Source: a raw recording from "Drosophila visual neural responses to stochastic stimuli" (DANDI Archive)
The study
The authors image neurons of the motion-detection circuit in the optic lobe of living Drosophila while the flies view visual stimuli. They alter ion channel expression in single cell types to ask how the timing of excitatory and inhibitory inputs to the direction-selective T4 and T5 cells relates to speed tuning. Mi1 is an excitatory medulla input to T4.

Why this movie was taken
It is one of many recordings of Mi1 activity, here from a female control fly with no manipulation listed (Mi1_GC6f); other flies in the set carry slowpoke RNAi in Mi1. Single panel: two-photon fluorescence (930 nm excitation) of GCaMP6f in Mi1, brighter when calcium rises. The clip is an excerpt (raw frames 5069-5848 of 11576), 0 to 59.69 s, 195 frames, each the average of 4 raw frames, so fast changes are blurred. Times assume 13 Hz; the series header says 3 Hz, taken to be an error. Smoothed by 1 px, fixed contrast, enlarged 2x; scale not recorded, orientation uncertain. Stored frames appear already motion-corrected, so jumps or black margins may occur; bleaching is uncorrected. Stripes or uniform flicker are probably stray stimulus light. The stimulus during this clip is not stored, and no structures are labelled. The clip was not chosen for its content and may be uneventful.

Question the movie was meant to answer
How does calcium in control Mi1 neurons vary over time during a visual stimulation session, and where in the field?

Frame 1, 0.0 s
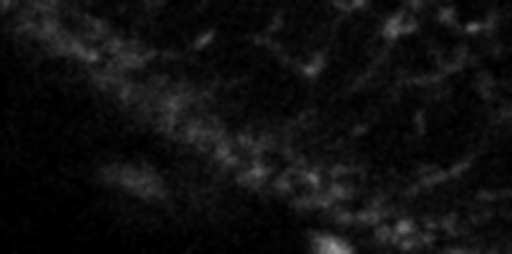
Mi1 neurons relay brightness increases toward the fly's motion detectors. Known anatomy puts roughly one Mi1 in each medulla column, with dendrites in layers M1 and M5 and its axon terminal in M9-M10 (PMC5991427). L1, which is inhibited by light, releases glutamate that inhibits Mi1, so a light increment relieves that inhibition and Mi1 depolarizes. That synapse is not the whole story: removing the glutamate-gated channel from Mi1 alone leaves its ON responses intact, and GABAergic inhibition helps too (PMC6845231). Calcium then enters, and acetylcholine released in M10 excites T4 dendrites. T4 compares this input with differently timed neighbours, so how fast Mi1 rises and falls matters for speed tuning. This fly is the control for loss of Slowpoke, a calcium-activated potassium channel expected to help shape that time course.

The section cuts many Mi1 cells at once. Their arbors merge into a continuous, beaded diagonal band, probably one synaptic layer; thin neurites on one side lead toward clumps that are probably arbors in another layer. The two smooth patches on the other side look like cell bodies, perhaps out of focus. Medulla neurons keep their cell bodies in the cortex around the neuropil, so the band could be the outermost arbors in M1 and the clumps M5; M9-M10 cannot be excluded.

GCaMP6f signal is now low and uneven, with no column or stretch of band clearly standing out. This fits near-baseline calcium, but uneven expression, focus and arbor density also set brightness, so only change over time will reveal activity.

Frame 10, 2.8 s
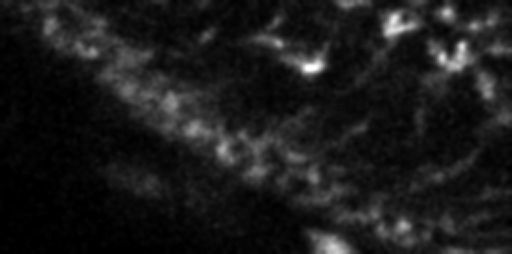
Mi1 neurons probably went through two calcium rises. In the first, most of the band brightened 1.5- to 1.9-fold within one averaged frame, by 0.3 s, and faded by 1.2-1.8 s, so many neighbouring columns rose together, as expected if a light increment released them all from inhibition. The dark tissue around them stayed dark, which argues against stray stimulus light.

The second rise was less uniform. A cup-shaped arbor across the neurites led: it was already filling at 1.5-1.8 s, while the band and the bright clump beside it were still flat or dimming. By 2.2 s the clump, the arbor nearest the band and the upper and middle band rose with it, and after a pause all rose again at 2.8 s, when the lowest stretch of band was still only half as bright relative to its first peak as the middle stretch. The cup's cell was therefore probably driven earlier or harder than its neighbours.

Focus is a real alternative for the cup: it replaces a thin neurite, while one smooth patch and a small spot fade, so the brain probably shifted slightly in depth. The joint rise of band and arbors between 2.5 and 2.8 s is the stronger evidence for calcium.

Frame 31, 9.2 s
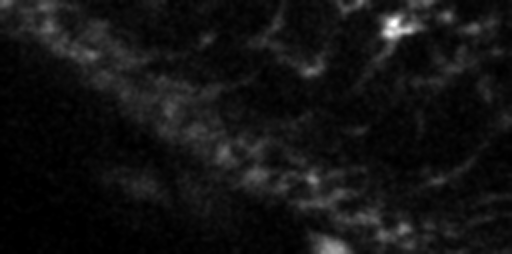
Mi1 neurons reach one of their strongest calcium rises, and only some columns take part, which fits a retinotopic map whose columns see different parts of the stimulus. The band dims at 3.7 s, then loads in pulses at 4.6 and 5.2 s, when the upper, middle and lower-middle stretches and all the clumped arbors are near their peak. The lowest stretch of the band, past a fairly abrupt border, stays low until about 6.5 s. It then partly recovers by 7-8 s and roughly holds to 9.2 s while the upper stretches fall. Columns facing darkening probably stayed inhibited while others were released.

Among the clumped arbors, the cup peaks by about 5 s and fades over about 4 s, whereas its neighbour loses some signal and then stays bright. GCaMP6f decays faster than that, so the fade probably follows declining drive rather than indicator kinetics. The cup's faint outline persists in place at 9.2 s, favouring calcium, though a thin neurite reappearing there leaves some focus drift possible. The smooth patch near the lowest stretch changes far less than the arbors, so a simple illumination change cannot explain the pattern.

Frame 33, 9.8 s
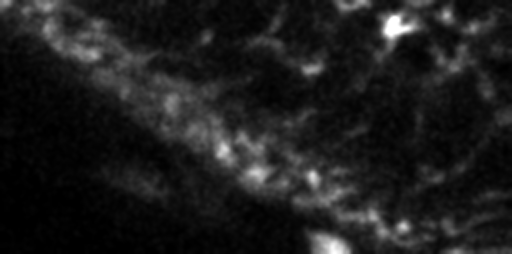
Mi1 neurons along the whole band are loading calcium together again, which fits a light increment reaching many columns and relieving L1's inhibition, although the stimulus is unknown. The band brightens by 9.5 s and further by 9.8 s, so the rise spans at least two averaged frames and has not clearly peaked. The upper stretches, which had been falling, reverse along with the rest.

The gain is strongest in the middle and lower stretches, where three compact spots already visible at 9.2 s intensify in place. They are probably varicosities, where voltage-gated channels would admit calcium close to release sites, though densely packed or strongly expressing arbors would also look bright.

The clumped arbors gain less, and the cup does not refill, unlike the earlier rise that these arbors led. The two compartments may therefore sample different columns here. Some thin neurites fade as the band brightens, so a small depth shift may contribute, but it would not easily explain such a widespread rise.

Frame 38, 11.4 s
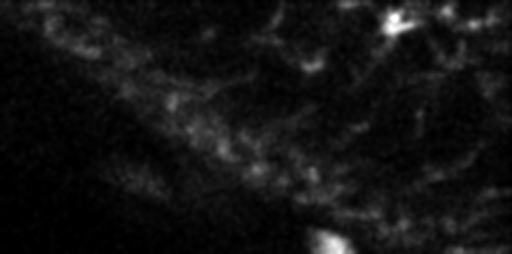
Mi1 neurons lose calcium across the whole band, in two steps, suggesting that excitatory drive fell, briefly returned, then fell again in many columns. The rise noted at 9.8 s had reached its peak: the band dims by 10.5 s, partly recovers at 10.8-11.1 s, then drops sharply by 11.4 s. The three probable varicosities fade in place, so those sites are losing calcium rather than moving away.

A widespread light decrement could do this: L1 would release more glutamate, Mi1 would hyperpolarize, calcium entry would stop and pumps would clear the remainder. Slowpoke may speed repolarization, but one control fly cannot show that. The final drop takes about one averaged frame, plausible for GCaMP6f but too coarse to give a decay time.

The brightest clumped arbor and the smooth patch beside the lower band keep most of their signal, which argues against dimmer excitation light. Some thin neurites sharpen as the band fades, so a slight focus shift may add to the loss.

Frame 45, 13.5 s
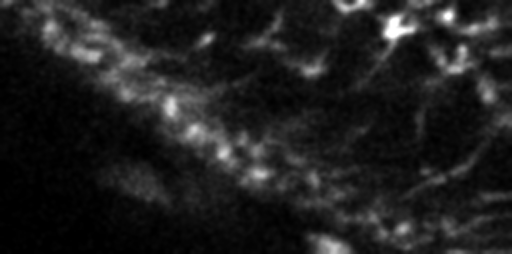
Mi1 neurons finish their calcium decline and then reload in two phases, slowly and then abruptly, as if weak drive returned before a stronger, shared excitation. The band is dimmest at 11.7 s, when the brightest clumped arbor also dips. Calcium partly recovers by 12.0 s, dips near 12.6 s and recovers by 13.2 s, then jumps about 1.5-fold within one averaged frame at 13.5 s through the upper, middle and lower-middle stretches, where probable varicosities light up in place. The lowest stretch does not join this jump. A light increment relieving inhibition of the other columns could cause it.

Timing differs between sites: the arbors flanking the brightest clump begin rising by 12.0 s, and a compact spot at the band's far lower end is already at its highest by 12.9-13.2 s and falls slightly at the main jump. These sites may belong to columns driven earlier.

Both smooth patches brighten at the jump as well, by about 40% beside the band and 15% below it, so depth or illumination may add to it. The unmoved lowest stretch and the falling spot show that a uniform gain in brightness is not the explanation.

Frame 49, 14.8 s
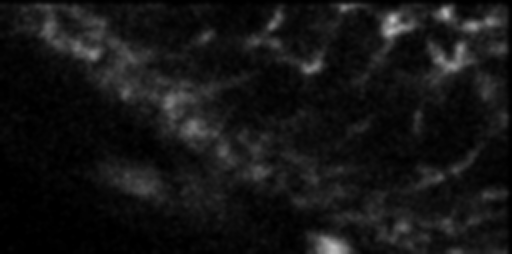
Mi1 neurons briefly lose calcium, reload, and then lose it again across most of the band, as if light decrements interrupted a shared excitation twice in just over a second. The probable varicosities dim by 13.8 s, recover in place by 14.2 s, mostly hold through 14.5 s and fall sharply by 14.8 s, when the band loses about 40%. Each loss takes about one averaged frame, so its true speed is hidden. Returning inhibition could drive both.

The second loss is not quite synchronous: the compact spot at the far lower end and the lower stretches already fade by 14.5 s, while the uppermost stretch is still gaining, which fits columns seeing different parts of the stimulus.

Unlike at 11.4 s, the brightest clumped arbor now dims with the band. The smooth patches follow the same dip, recovery and loss, though the final loss is only 15-20%. They are therefore not a steady reference; if they are Mi1 cell bodies, part of their change may itself be calcium. Weaker excitation light alone cannot explain a band loss twice as deep, but a little depth or illumination change may exaggerate it. An arbor at the edge of the field fades because the brain has shifted sideways, not because its calcium fell.

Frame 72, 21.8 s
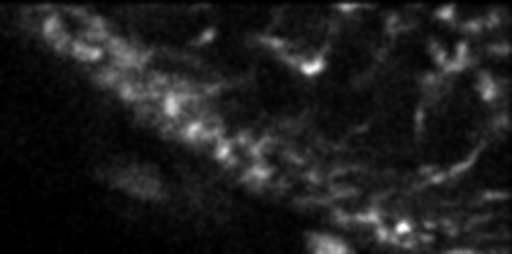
Mi1 neurons cycle through repeated calcium rises, near 15.1-16.6, 17.5, 18.2-18.5, 20.3 and 21.8 s, with troughs between them, so excitation is repeatedly granted and withdrawn. Alternating light increments and decrements could do this. The rises at 17.5 and 20.3 s last only about one or two averaged frames.

The rises recruit different columns. From 15.1 to 16.6 s the middle stretch, with the upper pair of varicosities, stays loaded while the stretch just below it, with the lower pair, nearly empties past a sharp border. At 18.5 s a weak rise spans the whole band. The far-lower spot fills strongly at 20.0-20.3 s with its neighbours but only a modest rise elsewhere, before the band reaches its low at 20.9-21.2 s. The strong rise at 21.8 s spans the whole band and lights varicosities on both sides of the border in their earlier places. Such groups, each moving as one, are probably the arbors of separate Mi1 cells, each following its own point of the visual field.

At 21.8 s the arbor nearest the band is strongly loaded, but the brightest clump, active at 16.0 s, stays dim; different drive could explain that. Both smooth patches brighten with this last rise, by 40-80% against about threefold for the upper and middle band, so a small depth or illumination part is possible but cannot account for it.

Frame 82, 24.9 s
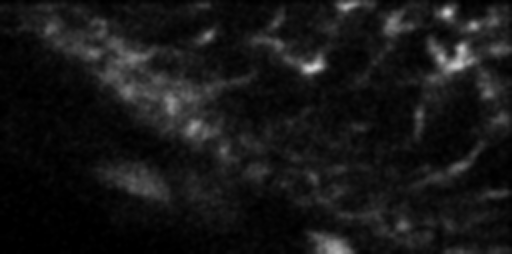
Mi1 neurons in different columns part company here: a shared calcium rise ends, then only some columns are excited again. The far-lower spot and the lowest stretch beside it have already faded by 22.5 s, while the upper and middle stretches are still loaded; these drop by 22.8 s. The columns at the far end therefore lost their drive first.

Calcium returns to the upper and middle stretches in two pulses, a brief one at 23.1 s and a stronger one that peaks at 24.3 s and is falling by 24.9 s. At 24.3 s the upper pair of varicosities refills strongly, but the lower pair, only slightly further along, and the band beyond it barely recover. The border is the one that held at 15-16.6 s, so it probably marks where one Mi1 arbor ends and the next begins, with only the cell on one side released from inhibition.

The V-shaped arbor follows the upper and middle band, and the arbor nearest the band stays loaded between the two pulses. The brightest clump at first stays almost silent and recovers only partly by 24.3 s, so it was probably driven differently. The smooth patch beside the band gains about 30% during the second pulse, well under the varicosities' 80%, so illumination is an incomplete explanation, and it cannot produce the difference across the border.

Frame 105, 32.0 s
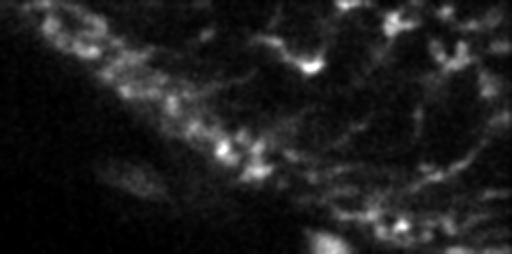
Mi1 neurons pass from staggered excitation through a deep, shared calcium trough to one of the strongest joint rises so far. At 26.2 s the upper and middle band, the clumped arbors and the far-lower spot are loaded, while the lower-middle stretch lags; it fills by 27.4 s, as the arbor nearest the band fades. Most of the band drops abruptly at 27.7 s and stays low, with small flickers, to 31.1 s, probably under sustained inhibition. The far-lower spot does not share this quiet: it fills strongly in pulses at 28.3, 28.9 and 29.8 s, so its cell was still being excited while most others were held down.

Band and arbors begin to reload at 31.7 s and are strongly loaded together by 32.0 s, two- to threefold above the trough along most of the band. The formerly lagging stretch is now among the brightest, so its earlier border reflected its input, not weak expression. Long inhibition may have primed this rise by removing channel inactivation, but a larger light increment would also suffice.

The smooth patches lose signal into the trough and regain about a third at the rise, so depth or illumination may contribute a little, but they cannot explain a rise this large. The pulses confined to the far-lower spot mean it is driven on its own schedule rather than simply running ahead of the band.

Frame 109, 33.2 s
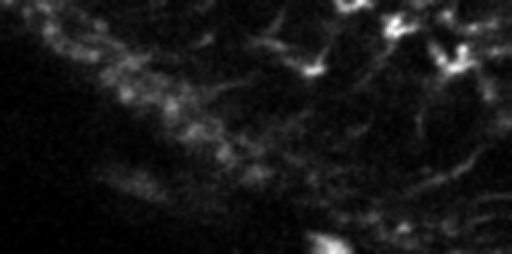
Mi1 neurons in the band lose calcium while an arbor farther away gains it, so excitation is being redistributed across cells rather than withdrawn everywhere. The far-lower spot falls first, by 32.3 s. The lower varicosities dip slightly, hold through 32.6 s, then fade in place over the next two averaged frames. The upper and middle stretches lose less, and by 33.2 s the formerly strong lower stretch is again the dimmer one. L1's inhibition probably returns to different columns at different times.

The V-shaped arbor away from the band brightens mainly between 32.3 and 32.6 s and stays bright to 33.2 s, while the arbor nearest the band weakens only at the end. These arbors may serve columns still receiving light increments, or may clear calcium more slowly, though slower clearance alone cannot explain a new rise. Opposite changes argue against weaker excitation light; a thin neurite sharpening beside the band leaves a small depth contribution possible.

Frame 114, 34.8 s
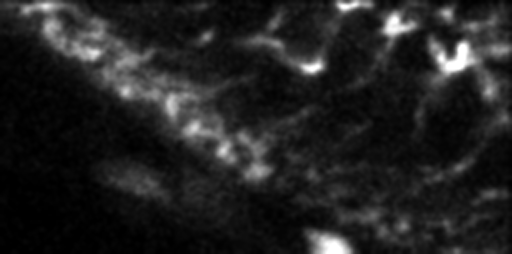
Mi1 neurons reload calcium in two steps, and the columns do not peak together. A modest rise spreads over the band by 33.8 s, dips at 34.2 s, then resumes strongly at 34.5-34.8 s. The far-lower spot is brightest at 33.5 s, before the band's first peak. After the dip it is bright again at 34.5 s but already fading at 34.8 s, while the upper band still gains; the lower varicosities are nearly full by 34.5 s. The spot's columns run ahead on this occasion, as they would if a light increment released them from inhibition first.

The V-shaped arbor fills through the first step and stays intense, hardly dipping at 34.2 s, and the arbor nearest the band joins too, so the opposite changes seen at 33.2 s give way to wider excitation.

Both smooth patches dip with the band at 34.2 s and then brighten by about 40% in the final rise, against about 60% for the band, so illumination or depth may contribute appreciably to both changes. The safest evidence for calcium is the disagreement between sites: the spot ends this rise where it began it, while the uppermost stretch gains by two thirds.

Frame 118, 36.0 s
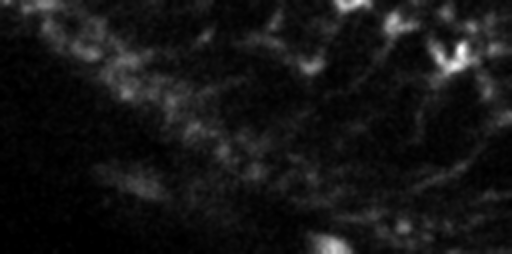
Mi1 neurons lose calcium across the whole band in stages over about 1.2 s. The varicosities fade in place, clearly by 35.1 s, then more gradually, with another marked loss by 36.0 s, when the band is at about half its level of 34.8 s. Excitatory drive probably wound down stepwise as inhibition returned, although clearance of a large calcium load could slow the fall too.

The arbor nearest the band is bright again at 35.4 s and fades mainly by 36.0 s, repeating its late weakening at 33.2 s. It may clear calcium more slowly or belong to a column darkened later. The V-shaped arbor loses only about a quarter. The far-lower spot recovers slightly by 35.4 s while the band holds or falls, so its column apparently receives separate drive.

The smooth patches fade as well, by about 20% beside the band and a third below it. Illumination or depth may therefore account for part of the common fall, and the different extents and timings of band, V-shaped arbor and far-lower spot are the better sign of calcium.

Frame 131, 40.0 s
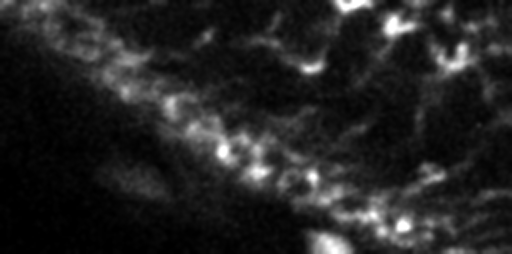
Mi1 neurons pass through a deep calcium trough and then three rises, the last of them the strongest of the recording so far, that recruit different columns, so drive is being redistributed over the visual map as well as repeated. Most of the band stays low at 36.6 and 37.2 s, probably under inhibition, yet the far-lower spot is already strongly loaded at 37.2 s, again before a band-wide rise.

From 37.5 to 38.2 s the uppermost stretch, the V-shaped arbor and the lower stretches load, while the middle stretch with the upper pair of varicosities lags and the arbor nearest the band stays dim. Calcium is largely lost at 38.5-38.8 s. A brief rise at 39.1 s, strongest in the lower stretches and the spot, is gone by 39.4 s. At 40.0 s the band jumps by about 60% in one averaged frame, the lower stretches most loaded, and now the middle stretch and the arbor nearest the band join; the V-shaped arbor and uppermost stretch only match their level at 38.2 s.

Both smooth patches brighten at 40.0 s, by about 30% beside the band and two thirds below it, so illumination or depth may inflate this last jump. They cannot explain why the middle stretch and its neighbours part ways at 38.2 s.

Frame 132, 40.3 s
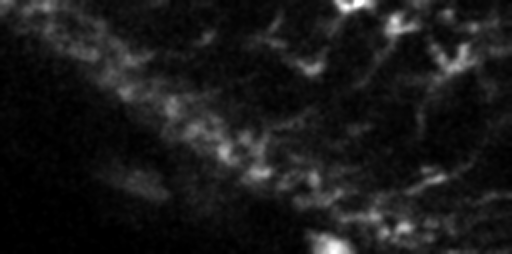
Mi1 neurons in the middle and lower columns lose much of their calcium within a single averaged frame, so the excitation that had just loaded them at 40.0 s was cut short rather than wound down in stages as at 36.0 s. The varicosities fade in place, and the far-lower spot falls with them instead of ahead, so any lead its columns have is not evident at this offset. The uppermost stretch, less loaded beforehand, loses less. A light decrement restoring L1's glutamatergic inhibition could hyperpolarize these cells and close their calcium channels; GCaMP6f decay is compatible with so quick a fall, but averaging hides its true speed.

The arbor nearest the band dims at the same time, unlike its late fading at 36.0 s, so slow clearance in that arbor now looks less likely than separate drive. Both smooth patches hold their signal, arguing against weaker excitation light. Several thin neurites sharpen, however, so a small depth shift probably exaggerates the loss.

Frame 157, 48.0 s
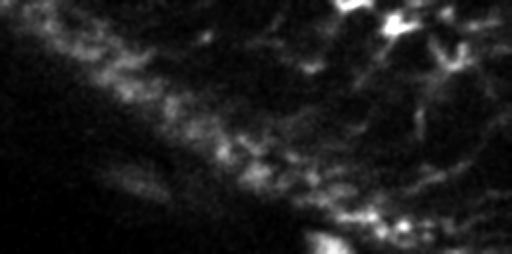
Mi1 neurons in neighbouring columns probably take turns being excited: two arbors load calcium while the clump between them stays low, then the balance reverses. First the band, most of all its lower stretches, refills strongly at 40.9-41.2 s and loses about half of its signal in one averaged frame at 41.5 s, among the steepest falls so far. After that trough the V-shaped arbor and the arbor nearest the band are strongly loaded by 42.8 s. The V stays bright through 46.2 s while the lowest stretch of band is mostly low, filling only in brief pulses near 44.6 and 46.2 s. By 46.8 s the V has faded and the intervening clump is filling along with its neurite; at 48.0 s that clump is intense and the whole band has reloaded. Inhibition lifting from different columns in turn could do this.

The far-lower spot pulses at 44.6 s and is bright again by 46.8 s, before most of the band.

A process beside the V brightens and fades with it, so depth may contribute. The smooth patches flicker with the shared pulses but do not follow the slow exchange between V and clump, and opposite changes in adjacent arbors cannot come from illumination alone.

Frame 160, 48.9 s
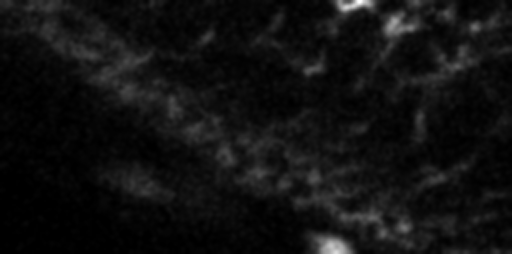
Mi1 neurons lose the calcium they had loaded by 48.0 s, with the lower columns unloading progressively while the upper ones hold on until a shared final drop. The far-lower spot and adjoining band fade at 48.3 s and again at 48.6 s, whereas the upper stretch dips and then slightly recovers by 48.6 s. By 48.9 s the whole band is dim and the varicosities have faded in place. Inhibition probably returned to the lower columns first.

The clump that was intense at 48.0 s is still well loaded at 48.6 s and weakens mainly with the final drop, as does the arbor nearest the band, so their drive probably ended with that of the upper band.

The smooth patches share these steps at lower strength: both dip at 48.3 s, and at 48.9 s they lose about a fifth while the band loses two fifths. The final drop is therefore too deep for a uniform dimming that would affect patches and arbors alike, but some illumination or depth change is likely, and a neurite newly crossing the V-shaped arbor points to depth.

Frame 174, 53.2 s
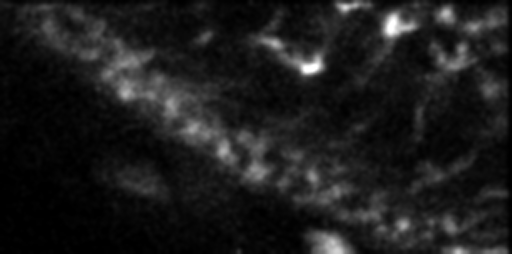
Mi1 neurons at opposite ends of the band are excited in succession, so two groups of columns take turns. The lowest stretch and far-lower spot load by 49.5 s and are strongest at 50.5 s, while the upper band gains less and the arbor nearest the band stays weak. Calcium then falls almost everywhere by 51.7 s, though the spot is still visibly loaded at 51.1 s. At 52.0 s the middle and lower-middle stretches reload abruptly with the arbor nearest the band, while the lowest stretch lags. Most of this is lost by 52.9 s, and at 53.2 s the band nearly doubles within one averaged frame, as the neighbouring clump becomes intense; the lowest stretch and spot recover only partly. Inhibition probably lifted from different parts of the visual map in turn.

The spot trails this second group of rises, so its column has no fixed lead; order probably depends on the stimulus. The near arbor's outline was already there when dim, favouring calcium over focus. The smooth patches ignore the first rise but brighten by 30-50% at 53.2 s, so a small shift of the brain or a change in light may add to that jump, which is still larger in the upper, middle and lower-middle stretches.

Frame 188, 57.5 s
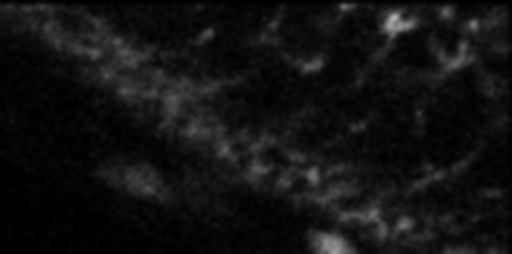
Mi1 neurons split into loaded and unloaded columns for about 2 s, then join in a wider calcium rise that collapses into a shared trough. By 53.8 s the lower-middle stretch has emptied while the middle stretch just above it stays loaded, most strongly at 54.5 s. The border lies between the upper and lower pairs of varicosities, as it did at 15-16.6 and 24.3 s, and is still there at 55.4 s. Signals on the same side of it rise and fall together and those across it are largely independent, so the border is probably where the arbors of neighbouring Mi1 cells meet, and only one cell is being released from inhibition.

After a dip at 55.7 s, the band nearly doubles in one averaged frame at 56.0 s as the lower pair refills in place, so cells on both sides are now excited. The V-shaped arbor has been filling since 54.8 s and is now intense, as are the other clumped arbors. By 56.6-56.9 s band and arbors have lost most of this calcium, probably as inhibition returns broadly, and the shared trough continues to 57.5 s.

The smooth patch beside the band gains about 30% at 56.0 s and then fades little, so illumination explains at most a small part of the rise and not the collapse; slight depth movement remains possible.

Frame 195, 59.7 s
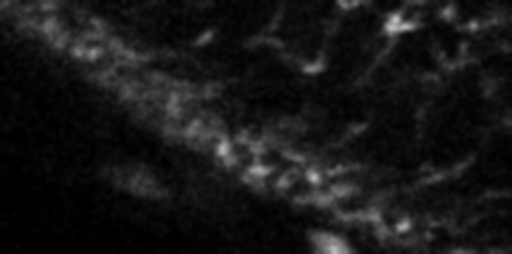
Mi1 neurons fire off one brief, shared calcium rise and then a slower one weighted toward the lower columns, so the clip ends with drive still shifting over the visual map. The far-lower spot gains slightly by 57.8 s, while most of the band is still in its trough. By 58.2 s the band and clumped arbors load together, strongest in the lower pair of varicosities, whose signal about doubles, and most of that calcium is gone by 58.5 s. A short light increment relieving inhibition could do this.

The second rise builds from 59.1 to 59.4 s, and its earliest and largest gain beyond the first rise is in the lowest stretch, where a spot that had responded weakly at 58.2 s now exceeds its earlier peak. The lower pair refills in place and still holds at 59.7 s, as the far-lower spot slips back. The upper pair and the uppermost stretch gain more gradually. The V-shaped arbor joins the first rise weakly but stays dim through the second, so its column probably lost its drive.

The smooth patches rise by only about 15% at 58.2 s and 20% or less during the build-up to 59.4 s, arguing that illumination is a minor part, though gradual dimming of the patch beside the band and sharper neurites suggest some depth drift.

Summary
Mi1 neurons carry ON signals to T4. In known circuitry, light increments relieve L1's glutamatergic inhibition; Mi1 depolarizes, admits calcium and releases acetylcholine, then unloads as inhibition returns. L1's direct synapse is not the only route, because ON responses survive loss of the glutamate-gated channel in Mi1 alone (PMC6845231). GCaMP6f reports only the calcium step here.

Mi1 calcium started low (0.0 s), then varied in two ways. One was fast and shared: nearly the whole band and the clumped arbors rose or fell together, often within one averaged frame (0.3 s), with abrupt losses at 14.8, 27.7, 41.5, 48.9 and 58.5 s and jumps at 21.5, 31.7, 53.2 and 56.0 s. The highest band-wide levels came at 5.2 and 40.0 s, the lowest at 11.7 and 20.9-21.2 s. The other was slower and local, lasting roughly one to four seconds: the middle stretch loaded without the lower-middle one at 15-16.6, 24.3 and 53.8-55.4 s, the lowest stretch stayed low through the 5.2 s peak but led at 50.5 s, and the far-lower spot pulsed alone during the trough at 28.3-29.8 s. Shared and local excitation probably combine over a retinotopic map, but the stimulus is unknown.

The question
Partly answered. Calcium in these control Mi1 neurons fluctuates throughout the clip, in the band, its varicosities and the clumped arbors, without a clear overall decline. The fast part is common to the field; the slow part divides the band into about six groups with sharp, fixed borders, probably the arbors of single Mi1 cells or small sets of them. The smooth patches, probably cell bodies, follow the fast part at about a third of its strength. Illumination affecting all structures alike cannot explain that or the local differences, but a share of the common flicker could come from light or depth; it did not follow sideways movement. Stimulus tuning, true kinetics, layer, column identity and Slowpoke's role remain unanswered, because the stimulus is missing, frames are averaged, depth may drift, and this is one control fly.

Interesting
1. A border between the upper and lower pairs of varicosities stays in one place for the whole clip, and the two sides are largely independent once the shared part is set aside. It is probably where neighbouring Mi1 arbors meet rather than a stimulus edge. The border is secure, the cell assignment likely. Label single Mi1 cells and map receptive fields along the band with small flashes.

2. Neighbouring clumped arbors change in opposite directions: the V is loaded at 42.8-46.2 s, then fades as the adjacent clump fills by 48.0 s. They may be separately driven columns, or depth may contribute. Moderately sure. Image volumes with a calcium-insensitive red marker.

3. The fast changes reach almost every arbor at once, while slow changes are local. A full-field flicker in the stimulus, or a signal pooled across columns, could be shared; illumination or depth could add. The pattern is secure, the cause is not. Align this recording to its stimulus and compare flies shown a constant grey screen, imaging fast enough to resolve the falls, with and without slowpoke RNAi.

